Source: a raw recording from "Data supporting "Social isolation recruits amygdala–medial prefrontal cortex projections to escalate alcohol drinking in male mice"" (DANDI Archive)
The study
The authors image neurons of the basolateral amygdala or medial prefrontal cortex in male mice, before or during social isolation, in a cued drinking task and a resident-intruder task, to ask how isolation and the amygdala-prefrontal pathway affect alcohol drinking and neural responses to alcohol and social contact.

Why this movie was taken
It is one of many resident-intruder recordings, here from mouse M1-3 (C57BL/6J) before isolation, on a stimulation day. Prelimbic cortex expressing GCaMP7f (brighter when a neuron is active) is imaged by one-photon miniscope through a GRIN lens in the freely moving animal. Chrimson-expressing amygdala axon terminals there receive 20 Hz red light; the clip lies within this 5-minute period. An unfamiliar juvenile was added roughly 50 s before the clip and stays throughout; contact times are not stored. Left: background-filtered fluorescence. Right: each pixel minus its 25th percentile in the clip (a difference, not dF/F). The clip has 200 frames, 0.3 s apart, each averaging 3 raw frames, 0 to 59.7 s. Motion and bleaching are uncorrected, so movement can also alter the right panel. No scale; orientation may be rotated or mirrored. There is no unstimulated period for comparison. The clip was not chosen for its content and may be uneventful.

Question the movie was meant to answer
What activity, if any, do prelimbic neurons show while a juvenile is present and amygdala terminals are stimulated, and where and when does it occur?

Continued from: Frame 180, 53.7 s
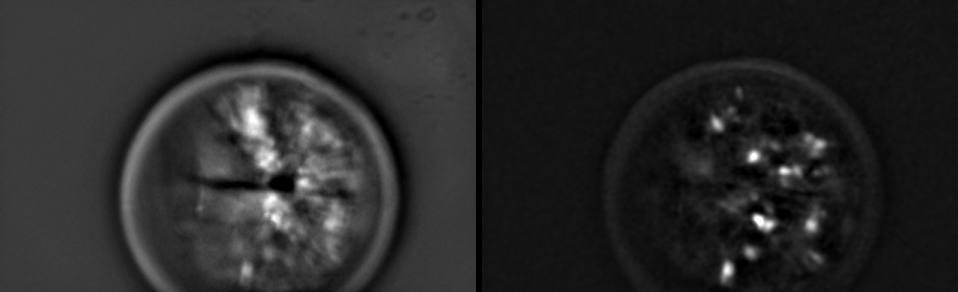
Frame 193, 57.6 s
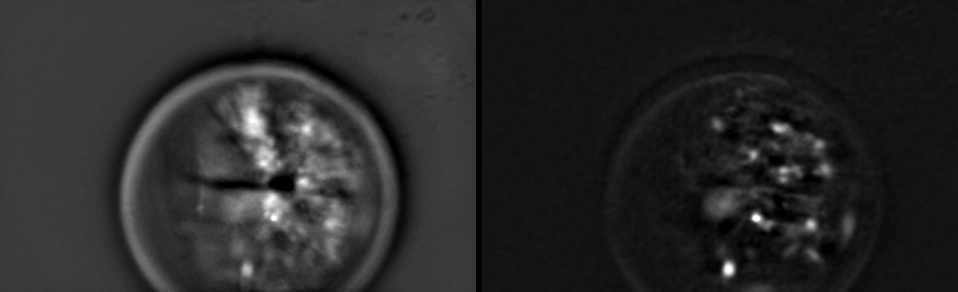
Prelimbic activity is handing over on both sides of the vessel: the neurons recruited around 53 s wind down as new sources switch on. Across the vessel, a broad, soft-edged source beside the vessel's thin end builds from 54.9 to 56.4 s and has eased only slightly by 57.6 s. It is probably an out-of-focus neuron or active neuropil, and its slow build suggests calcium adding up over repeated firing. The field-edge neuron dips at 55.2 s and then brightens again from about 55.5 s, and a cell nearer the side margin also dips and recovers between about 55 and 56.5 s, so both are probably firing again. The touching pair both dim, the brighter cell staying prominent as its partner fades further.

On the original side, the strong cell and the one farther from the vessel decline gradually, as expected if firing slows. A source near the side margin is distinct by 55.8 s, and another, farther from the vessel, climbs from 56.4 to 57.6 s. These opposing trends again suggest cell-specific input or inhibition.

The dark vessel band at 54.9 s and the streaks at 57.6 s accompany rim displacement and are probably movement; the broad source persists through calmer frames between them.

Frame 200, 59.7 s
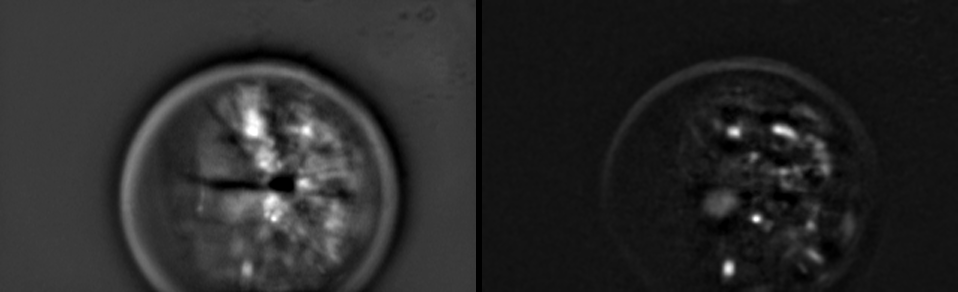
Prelimbic activity ends the clip still turning over, with firing building farther from the vessel on the original side. A compact neuron there, absent at 58.2 s, appears by 58.8 s, strengthens to 59.4 s and holds, probably a burst adding calcium faster than it is cleared. Its fainter neighbour is still visible beside it at 58.8 s before fading, so these are probably two cells, not one displaced cell. The elongated source farther along also brightens to about 59.1 s. Rim displacement could contribute to its stretching, and to the side-margin sources merging into an arc and the vessel darkening.

Across the vessel, the field-edge neuron, the brighter member of the pair and the broad source are still visible, but each has eased by roughly a fifth to a quarter since about 57 s. That fits slow clearance after earlier bursts rather than continued calcium entry. A cell toward the side margin dims more steeply, probably as its firing slows.

Overall, the minute shows sparse, staggered activity on both sides of the vessel, with no population-wide response. Amygdala, social and local contributions remain inseparable here.

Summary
Prelimbic neurons integrate local, amygdala and social input, and spiking opens calcium channels that brighten GCaMP7f. Red light should release glutamate from Chrimson-expressing amygdala terminals, exciting pyramidal cells and probably recruiting inhibitory interneurons. Over this minute the network stayed active through small, changing sets of neurons. Most cells brightened over one to a few seconds, then faded over several seconds more, so a bright cell is often one that fired earlier. Early on, cells on both sides of the vessel switched on at different times (0 to 6 s) and faded slowly past 11 s. Recruitment then crossed the vessel (11.4 to 14.4 s) and returned to the original side, where a tight cluster built up to 27.3 s and wound down by 36.3 s. Cells across the vessel fired at 33 to 37 s, others on the original side strengthened at 40 to 47.7 s, and a group across the vessel switched on at about 49 s. Both sides were active from 52 to 59.7 s. Tissue movement recurred, so streaks and dark bands along the vessel are not reliable evidence of activity.

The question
The movie answers this partly. It clearly shows where and when activity occurs: sparse, staggered calcium rises in soma-sized sources on both sides of the vessel, throughout the minute. These rises survive correction for tissue displacement, which stayed below about half the width of a small cell. I saw no population-wide response; the largest collective rise, at about 52 s, still involved a minority of sites. However, subtracting each pixel's 25th percentile hides activity that stays constant, so a steady response to 20 Hz stimulation could be missed. Unstimulated recordings from two other mice, made after isolation, show similarly slow transients, so this time course is not a signature of the stimulation. Without unstimulated periods in this mouse or contact times, the movie cannot show what amygdala input or the juvenile contributes.

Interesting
Some sites are reused. The field-edge neuron across the vessel switches on at about 0.6, 15.6 and 49 s and strengthens again at 55.5 s, with a silent gap between; several other sites also fire more than once. Certain cells may repeatedly join the active set. I am confident of the recurrence, but not of its trigger. Motion-corrected traces aligned to behavioural video could test it.

Decay is slow. Isolated transients took about 2.4 to 7 s to halve, against about 0.3 s for the same sensor after a brief response in fly neurons (PMC10060165). Tapering firing, strong calcium buffering by the sensor, or slow extrusion could explain this. I am confident of the slow decay, not of the cause. Spike recordings alongside imaging, or a lower expression level, would help.

Neighbours sometimes switch on within about a second (around 49 to 50 s and 52 to 53 s), perhaps through shared input or recurrent excitation. The second group only borders on what independently timed cells would produce. Confidence is low, because scattered light and neuropil can create false synchrony. Two-photon imaging and comparison of correlation against distance, with shuffled controls, could test this.

